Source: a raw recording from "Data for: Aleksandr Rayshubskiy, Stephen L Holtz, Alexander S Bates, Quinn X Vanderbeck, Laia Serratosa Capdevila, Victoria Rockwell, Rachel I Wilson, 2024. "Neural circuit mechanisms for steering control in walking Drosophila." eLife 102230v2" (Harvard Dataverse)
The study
The paper concerns neural circuits for steering in walking Drosophila. This part of the deposit is volumetric two-photon imaging of the central complex in living flies, inferred to be tethered on a ball: 177 trials from four experimental and four control flies. Pump puffs (presumably ATP) were apparently meant to activate P-EN1 neurons through the channel P2X2.

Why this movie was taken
It is one of many control trials, from a fly inferred to carry P2X2 without a P-EN1 driver. No puff is logged, so puff times are unknown. Top: green is channel 1, inferred to be GCaMP6f in E-PG compass neurons (brighter when calcium rises); magenta is the red detector, source unknown. Bottom: green dF/F of the same field, black-red-yellow-white for 0 to 2.4, relative to each pixel's 20th percentile. 250 frames, 0.2421 s each, covering 0 to 60.5 s. Each frame averages 3 volumes of 16 planes, so depths overlap. Spatially smoothed, contrast fixed within this movie, no motion correction, so brain movement can also change dF/F. The neuropil is not named; orientation and scale are unknown. Walking is not shown.

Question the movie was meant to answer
In a control fly, does the green signal change over the minute, and if so where and when?

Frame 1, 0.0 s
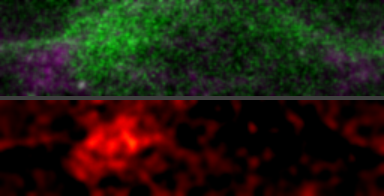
The E-PG neurons, the fly's compass cells, appear to hold a local patch of raised calcium in one flank of an arched neuropil. GCaMP6f is brightest there, and dF/F reaches roughly 1 or slightly more, while the opposite flank lies near its own low level. Because each pixel is compared with its own 20th percentile, the patch is probably real activity rather than just denser labelling, although brain movement could add to it.

In other work, E-PG cells tile the ellipsoid body and project to the protocerebral bridge. Local excitation and broad inhibition sustain one activity bump in the ellipsoid body, whose position tracks heading. P-EN neurons, driven by turning, feed back with an offset and push the bump around as the fly turns. A single patch suits the ellipsoid body better than the bridge, where a copy on each side is expected, but the neuropil is not named.

In experimental flies, ATP would open P2X2, a cation channel, depolarise P-EN1 and displace the bump. Without a driver, this control should lack that route, so changes here should reflect the compass's own dynamics, sensory or walking input, or nonspecific puff effects. One frame cannot show whether the patch is stable, and with walking unseen, its heading cannot be read.

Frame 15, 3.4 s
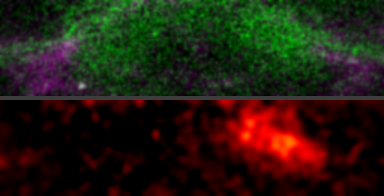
The compass moved its E-PG activity to the opposite flank, then let it fade and rebuilt it there. Calcium in the original flank rose further by 0.5 s, then fell close to its low level by 1.2 s, when the opposite flank was already active. That patch weakened and was barely distinguishable at 2.9 s, with faint signal on both flanks, before returning strongly by 3.4 s. The small bright spot beside the neuropil barely shifts, so brain movement is an unlikely cause of this exchange.

One flank falling as the other rises fits a single bump under mutual inhibition. At 1.2 s activity also reaches the lower edge, so the bump may have travelled around that side, but a jump is possible. A turn relayed by the fly's own P-EN cells could probably do this without P2X2. In other work, bump strength varies with movement, so the fading may reflect a pause; an unlogged puff's nonspecific effect remains possible.

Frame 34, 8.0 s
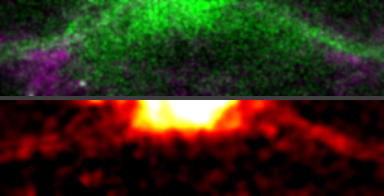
The E-PG compass kept a single bump, shifted it gradually from the flank toward the crown of the arch, then rapidly recruited cells at the crown. The flank patch strengthened by 4.1 s, edged crownward by 5.8 s, dimmed at 6.6 s and recovered at 7.3 s. By 8.0 s the flank had largely fallen and crown dF/F exceeded the 2.4 ceiling, with GCaMP6f itself visibly brighter.

This sequence suits an attractor bump moved by P-EN feedback, slowly at first and then fast. In other work, the E-PG peak rises with turning speed (PMC5440168), so a sharp turn is plausible; without walking or puff times, a nonspecific puff response cannot be excluded. The nearby spot shifts only slightly, too little to explain the broad crown rise. A thin band along the outer margin also brightened on both sides, in GCaMP6f with hardly any change in the red channel. It is probably calcium in E-PG processes outside the neuropil, which in other work run to the paired gall (PMC5440168), more than brain movement.

The crown is cut by the field edge, so earlier fading may partly mean that the bump lay outside view rather than weakened.

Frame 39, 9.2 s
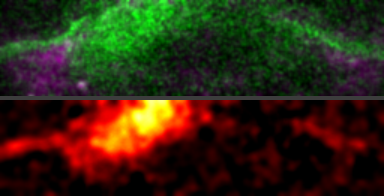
The E-PG bump slid from the crown down the flank nearest the small bright spot, travelling as one connected patch. The largest step came between 8.3 and 8.5 s, with slower progress after that. Cells on the leading flank gained calcium while those on the far side of the crown fell almost to their low level. The spot stayed nearly fixed, so this exchange reflects calcium more than brain movement.

Continuous travel favours the ring attractor being pushed along by P-EN feedback, as expected during a turn, over a jump between flanks. P2X2 should not be needed for this, but walking and puff times remain unseen.

The peak weakened from above the 2.4 ceiling to roughly 2 as activity spread along the arch. Recruitment may be easing as the turn slows, though part of the bump may have been out of view. GCaMP6f decays over hundreds of milliseconds, so the crown's lingering brightness may partly be a trailing signal from cells already less active.

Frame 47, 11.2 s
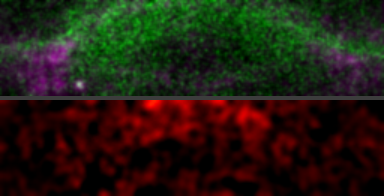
The E-PG bump peaked and then collapsed, leaving only weak, spread-out calcium. Cells down the flank were recruited strongly at 9.5 s, when dF/F approached the ceiling, so my suggestion that recruitment was easing at 9.2 s was premature. By 10.0 s the flank had faded, and the remaining peak sat near the crown with a weaker extension across it. Activity was below about 1 by 10.2 s, lingered faintly on the flank until 10.9 s, and by 11.2 s survived mainly as weak patches along the crown and far shoulder.

A drop this fast fits E-PG firing falling abruptly, with GCaMP6f decay smoothing the fall. No equally strong patch replaced it in view, unlike the earlier flank exchange. Drive probably fell as the fly slowed or stopped, although the bump could have moved beyond the cropped crown. The outer band dimmed too, while the red channel stayed steady, so E-PG processes probably quietened along with the bump and loss of focus explains little. The weak crown signal does not yet establish a relocated bump.

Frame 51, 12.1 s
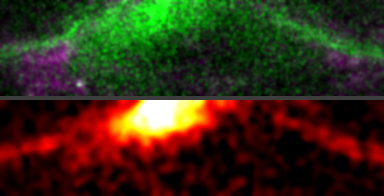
The E-PG compass rebuilt a strong bump at the crown within about a second, then shifted it slightly toward the flank nearest the small spot. Calcium first rose broadly across the crown at 11.4 s, with a weak extension onto the far shoulder. By 11.7 s it had condensed into one patch near 2, and its core passed the 2.4 ceiling at 11.9 s, as the far shoulder stayed low apart from its outer band.

Broad recruitment narrowing to one peak suits local excitation sharpened by ring-wide inhibition. The weak crown signal at 11.2 s was therefore probably a remnant or seed of this bump, which supports reduced drive rather than a lost heading, though entry from beyond the cropped crown remains possible. Renewed walking or turning could supply the drive; a nonspecific puff effect cannot be excluded.

The outer band brightened again on both sides together, with the red channel unchanged. This probably reports calcium in E-PG processes outside the arch rather than a shift in depth, as one bump is shared by cells sending axons to both sides of the brain.

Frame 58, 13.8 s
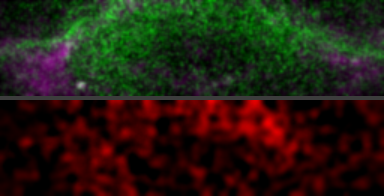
The E-PG compass again slid its bump from the crown down the flank nearest the small spot, then drew back and lost most of it. By 12.6 s the cells along that flank shared a broad peak just below the ceiling, while the crown's core had dimmed. The fall between 12.6 and 13.1 s was steep, to a little over 1. The lower flank dropped most, so the remnant at 13.1-13.4 s lay on the upper flank and the near side of the crown, before becoming diffuse at 13.6 s. By 13.8 s only faint calcium remained, slightly stronger on the far shoulder.

This repeats the earlier sequence of crown recruitment, flankward travel and collapse, roughly 4 s later. Repeated bouts of turning and stopping could drive it through native P-EN feedback, though repeated nonspecific puff effects remain possible. GCaMP6f decay probably accounts for part of the lingering signal, but a small drift back toward the crown is likely too.

The outer band faded on both sides as the bump collapsed while the red channel held steady, so the drop is mainly a loss of calcium and owes little to movement in depth.

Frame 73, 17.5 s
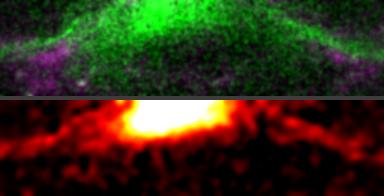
The E-PG compass settled on the far shoulder for about 2.5 s, then swept its bump onto the crown and strengthened it greatly. The faint far-shoulder calcium at 13.8 s grew in place to just over 1 by 14.6 s, so it was probably the seed of a relocated bump. That patch edged slightly crownward by 15.6 s, dimmed until 16.8 s and partly recovered by 17.0 s, while the opposite flank was near its low level. At 17.3 s one continuous arc spanned the far shoulder and crown, peaking above 2. By 17.5 s the far shoulder had fallen and a broad stretch of crown exceeded the ceiling, with raw GCaMP6f clearly brighter.

A weak, nearly stationary bump suits a fly holding its heading, perhaps standing still, with recurrent excitation preserving the position. A sudden turn could then drive the bump back through native P-EN input, though a nonspecific puff effect remains possible. The bridging arc favours a fast slide over a jump.

The brain shifted slightly and briefly at 17.3 s, perhaps as the fly moved, but this is far too small to create such an arc. The outer band brightened on both sides without a clear red change, as expected if E-PG processes there share the bump's activity.

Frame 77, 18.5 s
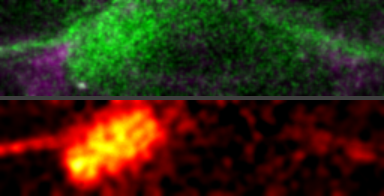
The E-PG compass carried its bump from the crown down the flank nearest the small spot for a third time, as one connected patch. Cells on the far side of the crown lost calcium first, by 17.7 s, while those toward the flank gained it. The lower flank joined by 18.0 s, and by 18.5 s its cells held the peak while most of the crown was near its low level.

With the sweep from the far shoulder just before, the bump has now crossed the whole visible arch in one direction in little more than a second. Native P-EN input during a sustained turn could drive it; a nonspecific puff effect remains possible.

The peak eased from above the ceiling to just under 2, but the bump has not collapsed as it did after the earlier slides. The outer band eased more on the far side than on the near side, so a uniform shift in depth explains little here.

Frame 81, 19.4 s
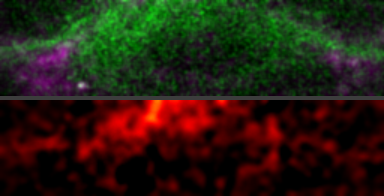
The E-PG compass reversed its bump, carrying it back from the flank to the crown, and then lost most of it in about a quarter of a second. Cells low on the flank dropped first, by 18.7 s. The peak then climbed as one connected patch and held near 2 at the crown through 19.2 s. By 19.4 s only weak calcium, about 1 at most, remained spread across the crown.

A continuous backtrack suits a ring attractor whose P-EN input has switched sides, probably as the fly turned back. Lingering GCaMP6f decay alone would not explain it, because crown cells gained calcium as the flank lost it. The collapse then resembles those after the first two slides, only delayed, and may mark a stop.

The final drop is steep for GCaMP6f decay, so part of the bump may have passed beyond the cropped crown. The outer band faded with it, but the red channel and the small spot held steady, so movement in depth adds little. A nonspecific puff effect remains possible.

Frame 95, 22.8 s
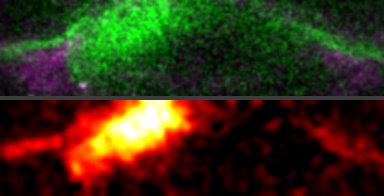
The E-PG compass stayed nearly quiet for about two seconds, then drove a strong bump from the crown down the flank nearest the small spot for a fourth time. By 19.9 s the weak remnant had shifted toward the far shoulder, so the backtrack probably continued as activity fell. Calcium was almost indistinguishable from background at 20.7 s, faint on the far shoulder at 21.1 s and on the crown at 21.6 s. By 22.4 s the crown's core passed the ceiling, and by 22.8 s the peak had spread flankward while the far side of the crown fell.

As before 17.5 s, faint far-shoulder activity preceded the crown burst. Recurrent excitation may hold a weak heading trace while the fly rests, until renewed turning strengthens and moves it through native P-EN input. Crown bursts now recur at intervals of roughly 4 to 6 s, which could reflect walking bouts or nonspecific puff effects. The outer band brightened on both sides again without a matching red change, as E-PG processes outside the arch probably became active with the bump.

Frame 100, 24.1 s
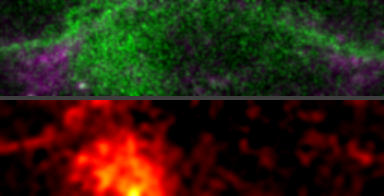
The E-PG compass carried its bump on past the flank to the lower edge of the view, rather than losing it as after the first two slides. The crown's core dropped below the ceiling by 23.3 s, and by 23.6 s calcium had spread into a broader, weaker patch on the flank, with dF/F well below its earlier peak. By 23.8 s cells nearer the lower edge had joined. At 24.1 s they held the peak, with raw GCaMP6f brighter there too, as the crown and upper flank fell.

Decay alone cannot explain new calcium at the edge, and the small spot stayed in place, so the bump was probably still travelling. This extends the path from far shoulder through crown and flank, as a sustained turn relayed by native P-EN cells would do. If this is the ellipsoid body, the bump may be entering an unseen part of the ring; its true peak may already lie outside the field, so its strength cannot be judged here.

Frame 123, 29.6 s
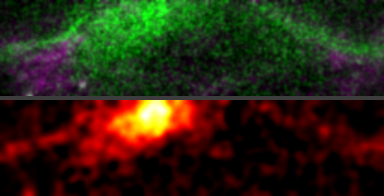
The E-PG compass turned its bump back from the lower edge, then held a weakening trace on the flank before a new crown burst. By 25.0 s the flank cells shared a broad peak near the ceiling, so the bump probably reversed rather than passing into an unseen part of the ring, as I suggested at 24.1 s. Activity weakened and leaned crownward at 26.0 s, recovered on the flank to roughly 1.5 at 26.7 s, and stayed there faintly through 29.2 s. By 29.4 s, a single sample later, the peak was already near the crown at about 2, and by 29.6 s its core approached the ceiling while the lower flank had fallen.

The lingering flank trace suits recurrent excitation holding a heading at low drive, perhaps during a pause. Renewed turning could then move the bump through native P-EN input. This burst follows flank rather than far-shoulder activity, and about 7 s after the last, which weakens the regular-interval idea. The outer band brightened modestly on both sides with the burst while the red channel did not rise, which again points to calcium rather than movement in depth; a nonspecific puff effect remains possible.

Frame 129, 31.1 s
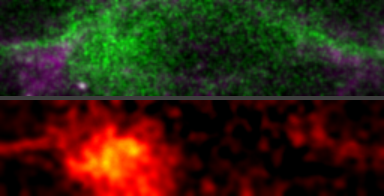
The E-PG compass carried its bump from the crown back down the flank nearest the small spot, returning it to where the weak trace had lingered before the burst. By 29.9 s the active cells formed one connected stretch along the flank. The crown fell steeply by 30.1-30.4 s, then travel slowed. By 31.1 s the lower-flank cells held a broader patch of about 1.5, reaching the lower edge, with the crown near its low level.

Because flank cells gained calcium as crown cells lost it, decay alone cannot explain the move. A brief turn away and back, relayed by native P-EN cells, is plausible; a nonspecific puff effect remains possible. The weakening may reflect falling drive as travel slows, or activity lying beyond the lower edge.

The near-side outer band brightened by 30.1 s, as the crown dimmed and the flank filled, so it probably carries processes of E-PG cells active on that flank.

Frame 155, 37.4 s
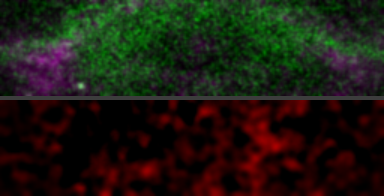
The E-PG compass lost its flank bump, rebuilt it on the same flank, then lost it again. By 32.1 s only a faint lower-flank trace remained. By 33.0-33.3 s the upper-flank cells shared a compact patch of about 1.5, which stretched toward the crown at 34.3 s and had nearly vanished by 35.2 s. A weak patch below 1 then reappeared lower on the flank, against the field edge, at 35.6-36.0 s, and a trace stayed on the flank through 36.4 s.

Return to the same flank after near-silent moments supports recurrent excitation preserving heading while drive falls, probably during pauses. Unlike most earlier rebuilds, neither began with a strong crown burst, which suits renewed movement with little turning. The lower position of the second suggests that the bump drifted while too weak to follow. A nonspecific puff effect remains possible.

By 37.4 s the flank trace was nearly gone and the opposite flank held a weak band below 1, perhaps a relocating bump, which one faint sample does not establish. The outer band dimmed as activity fell while the red channel held steady, so movement in depth contributes little.

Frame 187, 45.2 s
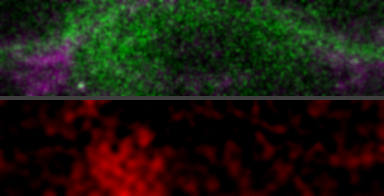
The E-PG compass briefly lit the far shoulder, stayed nearly silent for about 2 s, then sent a weaker bump along the familiar route through the crown to the flank nearest the small spot. The far-side calcium of 37.4 s gathered into a small patch near 0.8 at 37.9 s, which supports a relocated bump, but had faded almost to background by 38.6 s. Weak crown calcium returned by 40.6 s, so the far-side patch may have been its seed. By 41.3 s cells across the crown and far shoulder formed one broad arc, peaking near 1.5. The near crown led by 42.0 s, the upper flank by 42.5 s at below 1, and only a faint lower-flank trace was left by 43.0 s.

Activity nearly vanished again at 44.0 s, before lower-flank cells regained calcium from 44.5 s and shared a broad patch below 1 through 45.2 s. The bump therefore probably resumed close to its last heading.

Weak drive with modest turning through native P-EN cells could explain the lower peaks, although activity beyond the cropped crown might contribute; a nonspecific puff effect remains possible.

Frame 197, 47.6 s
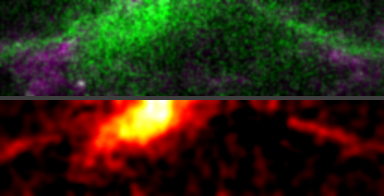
The E-PG compass let its weak flank bump die away, then built one of its strongest bumps at the crown in roughly a second. The flank cells faded through 45.7 s and were barely above background by 46.4 s. Crown cells gained faint, broad calcium at 46.9 s and reached about 1 by 47.1 s. By 47.6 s the core reached the 2.4 ceiling and activity had extended onto the flank nearest the small spot, while the far crown had fallen.

Such a steep rise suits renewed walking and turning, with ring-wide inhibition sharpening broad recruitment and native P-EN input probably shifting the bump flankward. The bump did not resume where it was last seen, so it may have moved while too weak to detect, or entered from beyond the cropped crown. A nonspecific puff effect remains possible.

A peak this high shows that bleaching did not cause the earlier low peaks. The outer band brightened on both sides with no red change, so calcium in E-PG processes there is likelier than movement in depth.

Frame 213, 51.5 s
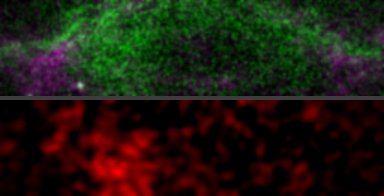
The E-PG compass moved its bump from the crown onto the flank nearest the small spot, held it there for about a second, then edged it back toward the crown before it faded. By 48.4 s the crown's core had fallen from above the ceiling to below 1, while lower-flank cells gained calcium, so the bump travelled as well as weakened. It dipped to just over 1 at 48.8 s and rebuilt in almost the same place, to about 1.6, by 49.6 s. GCaMP6f decay cannot produce that second rise. By 50.1 s the peak, still near 1.5, had climbed to the upper flank beside the crown.

A brief turn, a steadier heading and then a small turn back are plausible, with native P-EN input moving the bump and recurrent excitation holding it as drive fluctuates. By 50.8 s only a diffuse trace below 1 remained, suggesting another pause, although a nonspecific puff effect remains possible.

At 51.5 s weak calcium lies lower on the flank, reaching the field edge. The bump may be drifting that way, but one faint sample cannot establish it.

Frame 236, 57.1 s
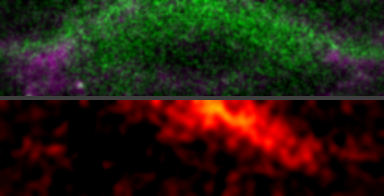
The E-PG compass rebuilt its flank bump, slid it to the lower edge as it died, and re-established activity on the far shoulder before extending it to the crown. Cells near the lower edge held about 1 at 51.8 s, and the patch then recentred upward, so the downward drift was real but brief. It peaked near 1.7 on the mid-flank at 53.2 s. By 53.7-54.2 s calcium had moved down to the lower edge and weakened, and by 54.4 s only a faint trace remained there.

Far-shoulder cells gained faint calcium by 54.7 s and led at about 1 by 55.2 s, with the flank near its low level, an exchange that suits one bump under ring-wide inhibition. The crown stayed quiet throughout this switch, so the bump probably crossed the unseen lower part of the ring, though a jump remains possible because the lower far side did not visibly brighten.

Activity weakened at 56.1 s and almost vanished at 56.6 s, then formed a crown-to-shoulder arc near 1.5 by 57.1 s. Renewed turning through native P-EN input could drive this; a nonspecific puff effect remains possible.

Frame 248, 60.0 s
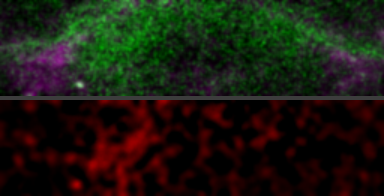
The E-PG compass let its bump fall back to the far shoulder, nearly lost it, then rebuilt it strongly at the crown, where it collapsed. By 57.6 s the crown was nearly quiet while shoulder cells held about 1, so the extension to the crown at 57.1 s was brief. After a near-silent sample at 57.8 s, crown cells gained calcium and reached about 2 by 58.6-58.8 s, edging toward the flank nearest the small spot without filling it. The peak halved within a quarter of a second, to about 1 at 59.0 s, and its weak remnant stayed along the crown until 59.8 s.

By 60.0 s only a faint flank trace remains, perhaps the same bump at low drive, though no slide linked the two.

The crown burst and rapid collapse match earlier episodes, probably turning through native P-EN input followed by a pause, but the usual slide down the flank is missing. Across the minute, this control's compass repeatedly moved and changed strength, so such changes alone cannot identify P-EN1 activation; nonspecific puff effects remain untested.

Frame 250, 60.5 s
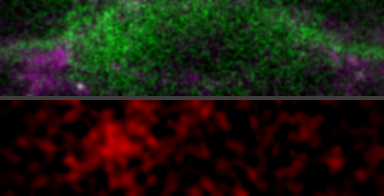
The E-PG compass kept a weak bump on the flank nearest the small spot and was perhaps beginning to strengthen it as the recording ended. The faint calcium trace of 60.0 s persisted on the same flank at 60.3 s, reaching toward the lower edge. By 60.5 s it had gathered into a more compact patch on the mid-flank, still below 1, with GCaMP6f slightly brighter there and only scattered low signal elsewhere.

Three successive samples in nearly one place support a real low-drive bump, probably held by recurrent excitation during a pause, although a trace this faint lies close to the background.

The final gain is small and rests on one sample, so it may be a fluctuation rather than renewed drive. Without a crown burst or clear travel, nothing here points to a new turn.

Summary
In other work, E-PG neurons form a ring attractor: local excitation and broad inhibition sustain one heading bump, and P-EN input moves it as the fly turns (PMC5440168). This arched neuropil, probably part of the ellipsoid body, mostly behaved that way. Calcium began on the flank nearest the small spot (0 s), shifted to the far shoulder by 1.2-3.4 s, then returned. Strong crown bumps appeared near 8, 12, 17.5, 22.5, 29.6 and 47.6 s, most exceeding dF/F 2.4 and then travelling down the near flank. The 17.5 s bump slid in from the far shoulder as one arc. Travel reversed at 18.7-19.2 s, around 25-26 s and at 49.8-50.1 s. Between bursts, activity often collapsed within a second to a weak trace, with near-silent spells around 20-21, 38.5-40 and 44 s. Later bumps were mostly weaker, apart from 47.6 and 58.6 s. The bump slid to the lower edge by 54.2 s and reappeared on the far shoulder at 55.2 s. It rose again at the crown at 58.6 s, collapsed there, and a weak trace ended the movie on the near flank. Turning and pausing could explain this, but walking was not shown.

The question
Yes: the green signal changes repeatedly, with no single response or lasting trend. It moves among near flank (0, 22.8, 45.2, 60.5 s), crown (12.1 s) and far shoulder (14.6, 55.2 s). Raw GCaMP6f brightens where dF/F rises at 12.1 and 22.8 s, while the red-channel structures and the small spot shift far less than the bump's width, so brain movement alone is an unlikely cause. Two other trials of this fly without logged puffs (13 and 18) show a similar wandering bump. The movie answers where and when clearly for the visible arch, but only partly overall: the crown and lower edge are cropped, and weak traces are ambiguous. It cannot say why. Without puff times or walking, neither spontaneous compass activity nor nonspecific puff effects can be assigned, and one control trial cannot exclude a puff effect.

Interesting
1. Crown bumps were usually the strongest, followed by travel to the near flank. This could reflect a turning bias, or faster turning during crown passages. Frequent flank activity may also raise those pixels' 20th percentile and lower their dF/F. The pattern is fairly clear here but not general: crown and near-flank bumps were about equally strong in trials 13 and 18. Compare absolute fluorescence in whole-ring sectors with turning speed.

2. Weak traces sometimes marked where activity returned (33.3, 45.2 s), but not before the 29.4 or 47.6 s crown bursts. Recurrent excitation may hold heading through pauses, imperfectly. Moderate confidence, because faint traces approach noise. Record walking in darkness and test whether trace position predicts the rebuilt bump.

3. The outer band brightened on both sides with crown and near-flank bumps (12.1, 30.1 s), but hardly with far-shoulder ones (14.6 s). The red channel stayed almost constant in brightness and sharpness, so movement in depth is unlikely. E-PG axons to the gall, which is paired (PMC5440168), could carry this calcium, although far-shoulder cells should have them too. Moderate confidence that it is calcium, low for the anatomy. Trace the band in single planes to the gall and compare each side with bump position.

